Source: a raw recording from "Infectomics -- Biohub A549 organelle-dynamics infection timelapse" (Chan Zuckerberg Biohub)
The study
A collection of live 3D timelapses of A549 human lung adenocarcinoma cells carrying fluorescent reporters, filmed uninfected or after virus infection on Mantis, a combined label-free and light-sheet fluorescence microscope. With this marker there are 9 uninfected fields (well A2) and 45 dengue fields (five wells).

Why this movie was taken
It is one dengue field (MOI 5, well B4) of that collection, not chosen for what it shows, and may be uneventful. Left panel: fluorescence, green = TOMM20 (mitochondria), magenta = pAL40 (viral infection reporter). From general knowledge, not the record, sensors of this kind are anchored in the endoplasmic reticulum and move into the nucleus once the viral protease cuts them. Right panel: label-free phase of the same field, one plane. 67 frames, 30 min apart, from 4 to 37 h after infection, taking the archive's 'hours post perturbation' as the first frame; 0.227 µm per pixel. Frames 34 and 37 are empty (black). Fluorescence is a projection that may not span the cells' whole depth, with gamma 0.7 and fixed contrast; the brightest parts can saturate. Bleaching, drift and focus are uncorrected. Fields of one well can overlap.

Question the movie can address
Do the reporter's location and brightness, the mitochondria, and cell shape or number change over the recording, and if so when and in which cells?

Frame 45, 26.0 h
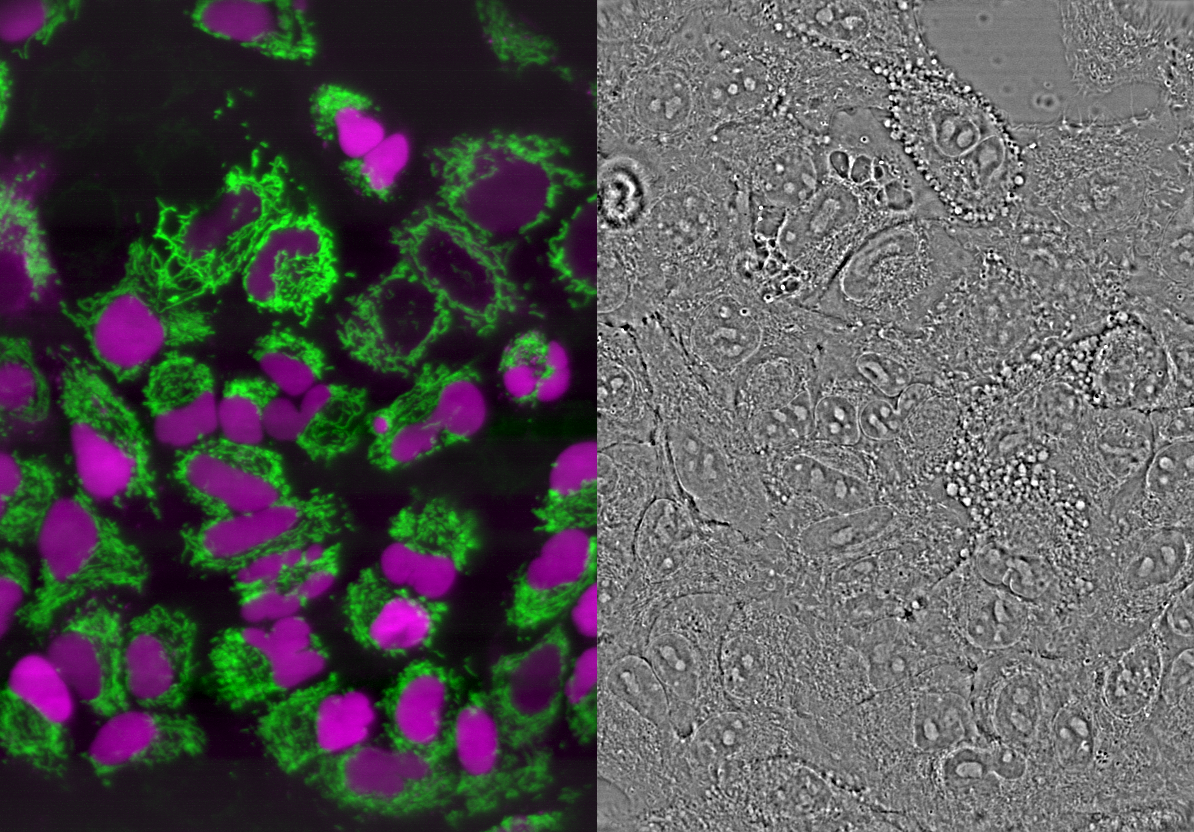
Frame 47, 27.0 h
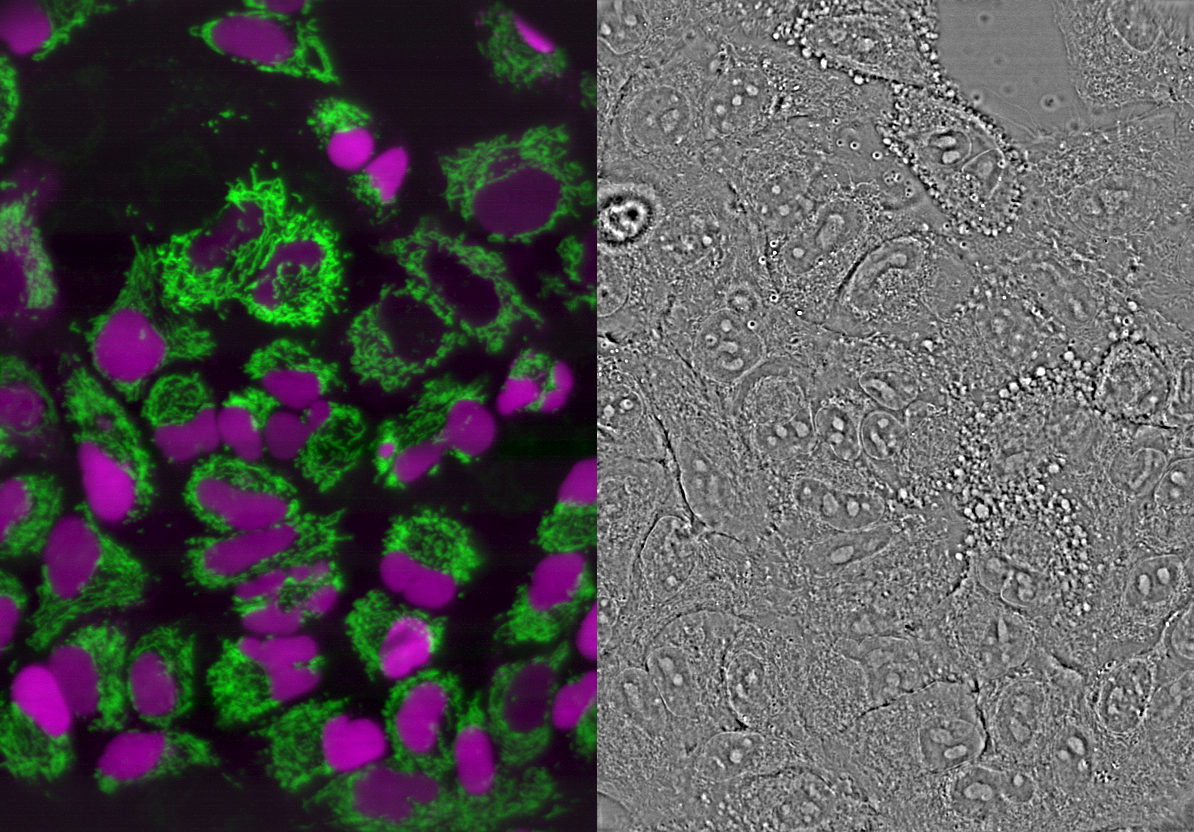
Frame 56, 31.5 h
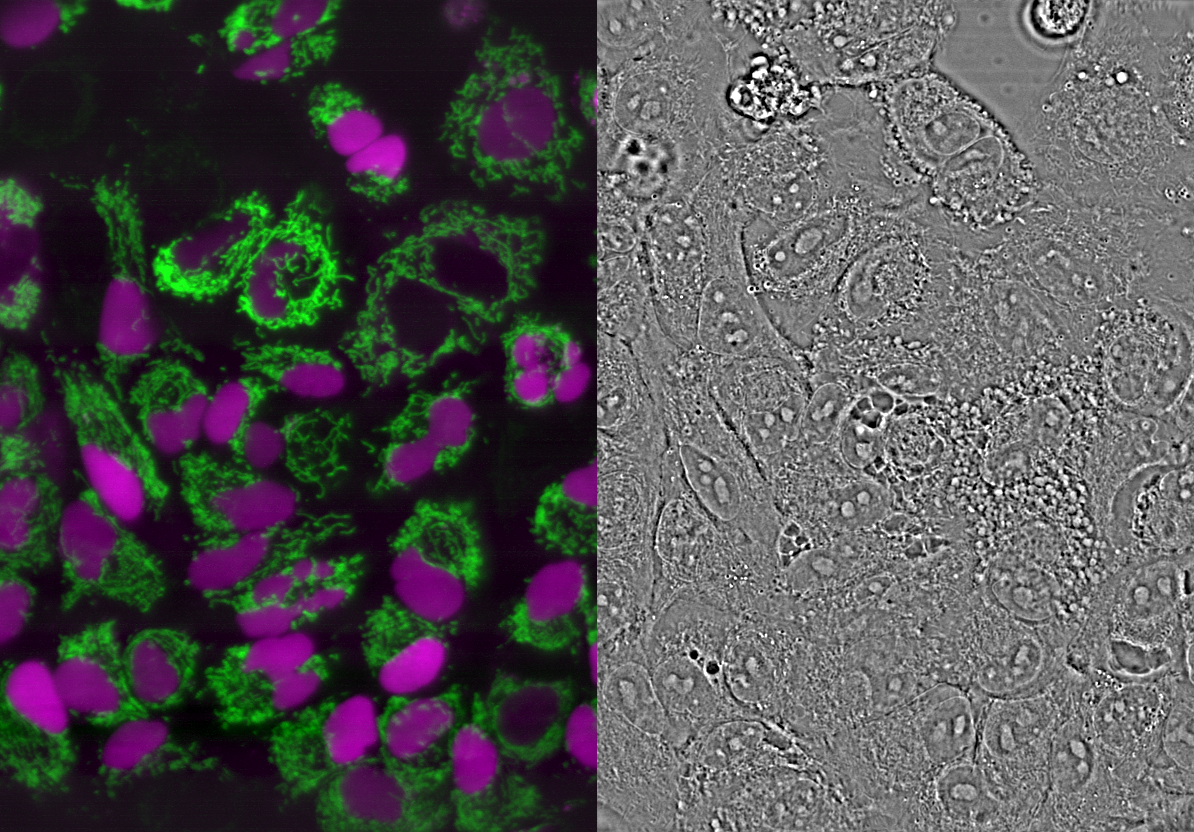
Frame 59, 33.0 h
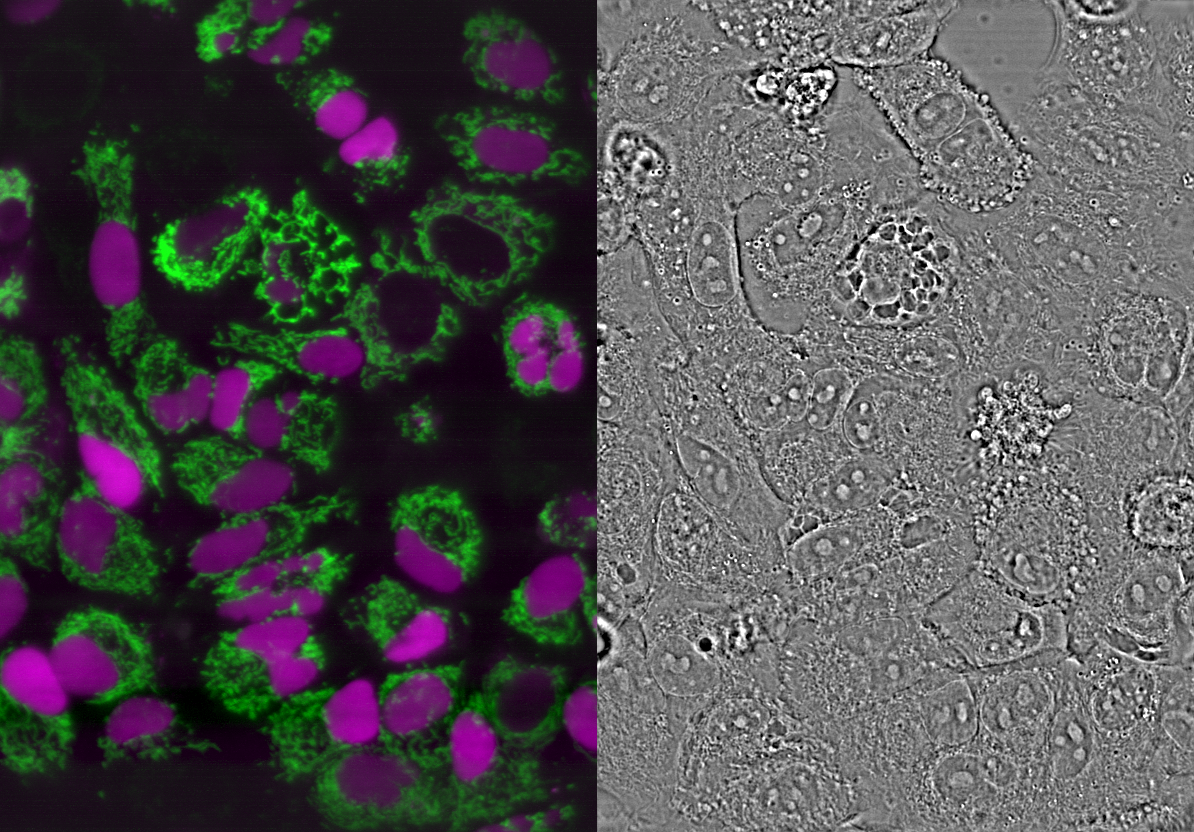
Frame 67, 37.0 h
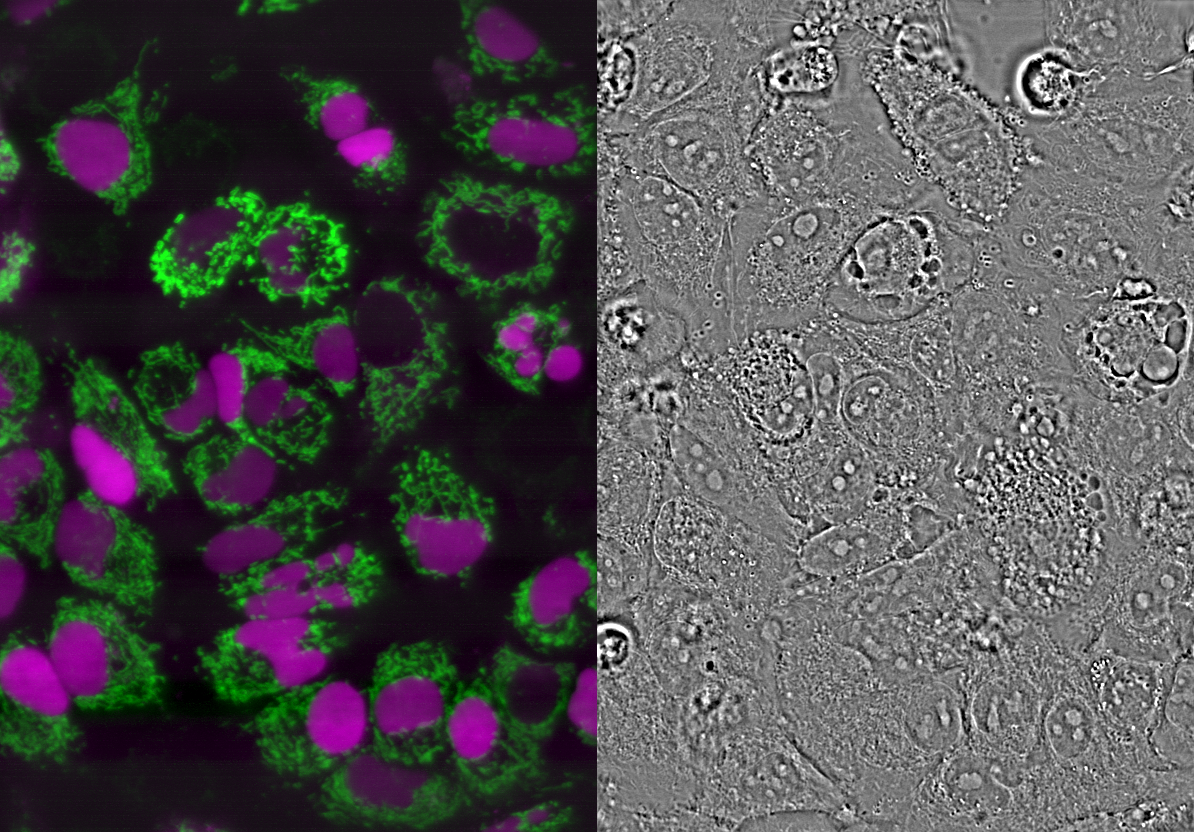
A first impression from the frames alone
Large vacuoles come and go one cell at a time. Seen: episodes run at 24-27 h, 29.5-32.5 h and from 32 h, with another cell vacuolated at 37 h. Mitochondria thin into strands or a mesh, then refill after clearance; the last episode is only shrinking. Cells with ordinary TOMM20 are included, and the two highly labelled neighbours swell about 8 h apart. Per the notes, sampled uninfected frames lack such vacuoles. Inference: a transient cell-autonomous failure of endosome or macropinosome processing, or ER or paraptosis-like swelling that is reversed. Recovery argues against a simple death pathway.

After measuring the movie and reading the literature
Some dengue-exposed cells fill with vacuoles, then empty
About a day after dengue virus was added, scattered lung cells filled with large clear vacuoles; of eight such cells followed, four emptied within a few hours and still looked intact for as long as they were watched, and no such cell was seen in sampled frames of two uninfected fields.

What is missing comes first. The vacuole membrane cannot be identified, because neither channel marks ER or endosomes; all controls come from one well; and eight conspicuous cells were followed, not every cell.

Between 24 and 37 h after dengue addition, several cells of this A549 field fill with large, clear, packed vacuoles. In the left cell of the bright TOMM20 pair they appear at frames 41-42, reach several micrometres and are gone by 47; the cell stays intact for the remaining 10 h. Its neighbour starts at 56, builds a ring around the nucleus and is only shrinking at 67. A central cell with ordinary labelling goes through it at 50-57. Mitochondria are squeezed into strands between vacuoles. Phase is a single plane, so focus could affect single cells, but the mitochondrial change makes a focus effect unlikely for the pair.

Two parts of the reader's account need correcting. Episodes overlap. Recovery is not general: the right-edge cell loses its mesh at 57 but is rounded and granular by 58-60. Mitochondrial refilling is visual; thresholded green area in the left cell does not rebound.

In well A3 one cell vacuolates at frames 39-43 and another at 42-48, and both look intact at 52 with magenta nuclei, although dark area near the second rises again later, unresolved. Well A4 has several such cells, some apparently emptied by 52-54. The B2 cell stayed vacuolated for about 10 h or more. In sum, 4 of 8 followed cells emptied and looked intact when last seen, one emptied and then rounded, and three were unresolved.

Vacuolated cells occur in 4 of 4 dengue fields and in sampled frames of 0 of 2 uninfected fields. A vesicle counter gives 4.4-11.5 large vesicles per late frame against 1.3-1.7. It includes debris, controls also rise with time, and early B2 already reads 2.4.

The best reading is late dengue-associated vacuolation that some cells reverse. Zika produces massive ER-derived vacuoles described as ending in paraptosis-like death; reversible endolysosomal swelling follows PIKfyve inhibition; BK polyomavirus causes transient vacuolation (abstract only). What remains new is the hours-long, reversible course in some dengue-exposed epithelial cells. Cause is untested, including cell autonomy: dying cells lie beside some vacuolating cells shortly before onset, yet debris in an uninfected field induced none. A census of all 45 dengue and 9 uninfected fields, with fluid-phase and ER markers, would decide.

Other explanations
1. ER-derived, paraptosis-like vacuolation as in Zika (35% for the compartment). For: same virus family. Against: 4 of 8 cells emptied and looked intact. Untested: ER marker.
2. Response to a dying neighbour (20% as main trigger). For: a dying or fragmenting cell lies close shortly before onset in A3 cell 1 (frames 35-39), A4 (40-44) and the B4 pair (55-56). Against: dying cells are common in dengue fields, and fragments in an uninfected field from frame 41 induced none. No statistical test was run.
3. Light, culture or well effect (12%). Against: controls share layout and timing and lack it. For: one control well only, and small dark vesicles rise there too.
4. Focus change or extracellular pockets (8% for the main cells). Against: mitochondria wrap around vacuoles. It may explain the large lower-right chamber at frames 52-62.
5. TOMM20 over-labelling (under 5%). Against: ordinary-label cells in B4 and A3 do it.
6. Cell-autonomous trigger: cannot tell. The pair's onsets differ by about 7.5 h, compatible with it but no proof.

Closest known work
Nearest opened: PMC6971992 (passages read), a review stating that time-lapse and electron microscopy showed extensive ER-derived vacuoles in Zika-infected cells, ending in paraptosis-like death (its ref 28, Monel 2017 EMBO J, listed as PMC5470047 in a check, not opened). Same: massive vacuolation in flavivirus infection. Left as new: dengue, A549, and emptying within hours in 4 of 8 followed cells.
PMC7508361 (passages read): Zika-infected human myoblasts, vacuolation at 48 h, caspase-independent. Differs: Zika, muscle cells, described as death.
PMC10803372 (passages read): PIKfyve inhibition gives endolysosomal vacuoles, most cells normal within 8 h of washout. Differs: a drug, no virus.
PMC11581322 (abstract opening only): massive entry of BK polyomavirus gives transient vacuolation of kidney cells from 3 h. Same: virus-associated, transient, a fraction of cells. Differs: DNA virus, very high dose, early entry wave.
PMC8121593 (abstract only): dengue exposure vacuolates blood monocytic phagocytes. Differs: cell type, and no further replication measured.

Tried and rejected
- First vesicle detector: rejected; about 160-940 hits per frame in all movies, controls included.
- Second detector: rejected; marks only one vesicle in the obvious ring cell at frame 61.
- Third detector: marks obvious cells but also granules and debris; used only with a size cut of at least 110 px. At 150 px, clusters remain in only two A4 frames.
- Per-cell vesicle traces: a control box reaches 667 (the B4 left cell 535, A3 cell 1 490), so these traces do not identify an episode by themselves.
- Dark-pixel area per box: times known episodes, does not find them; control-tile 99th percentiles are 1697 and 1406. The left box rises again to 1341 at frame 60, probably overlap with the right cell. The central box has an earlier value of 843 at frame 33. A3 cell 2's box peaks at 2021 at frame 37 beside a dying neighbour and rises to 2721 at frame 63, which may be recurrence in that cell or another cell: unresolved, and if recurrence it weakens 'recovered'.
- Reporter level as predictor: not resolved. The pair boxes read about 45-83 throughout, A3 cell 2's 90-180.
- Not done, call limit reached: census of every cell, remaining fields, statistical test of neighbour death, any compartment marker.

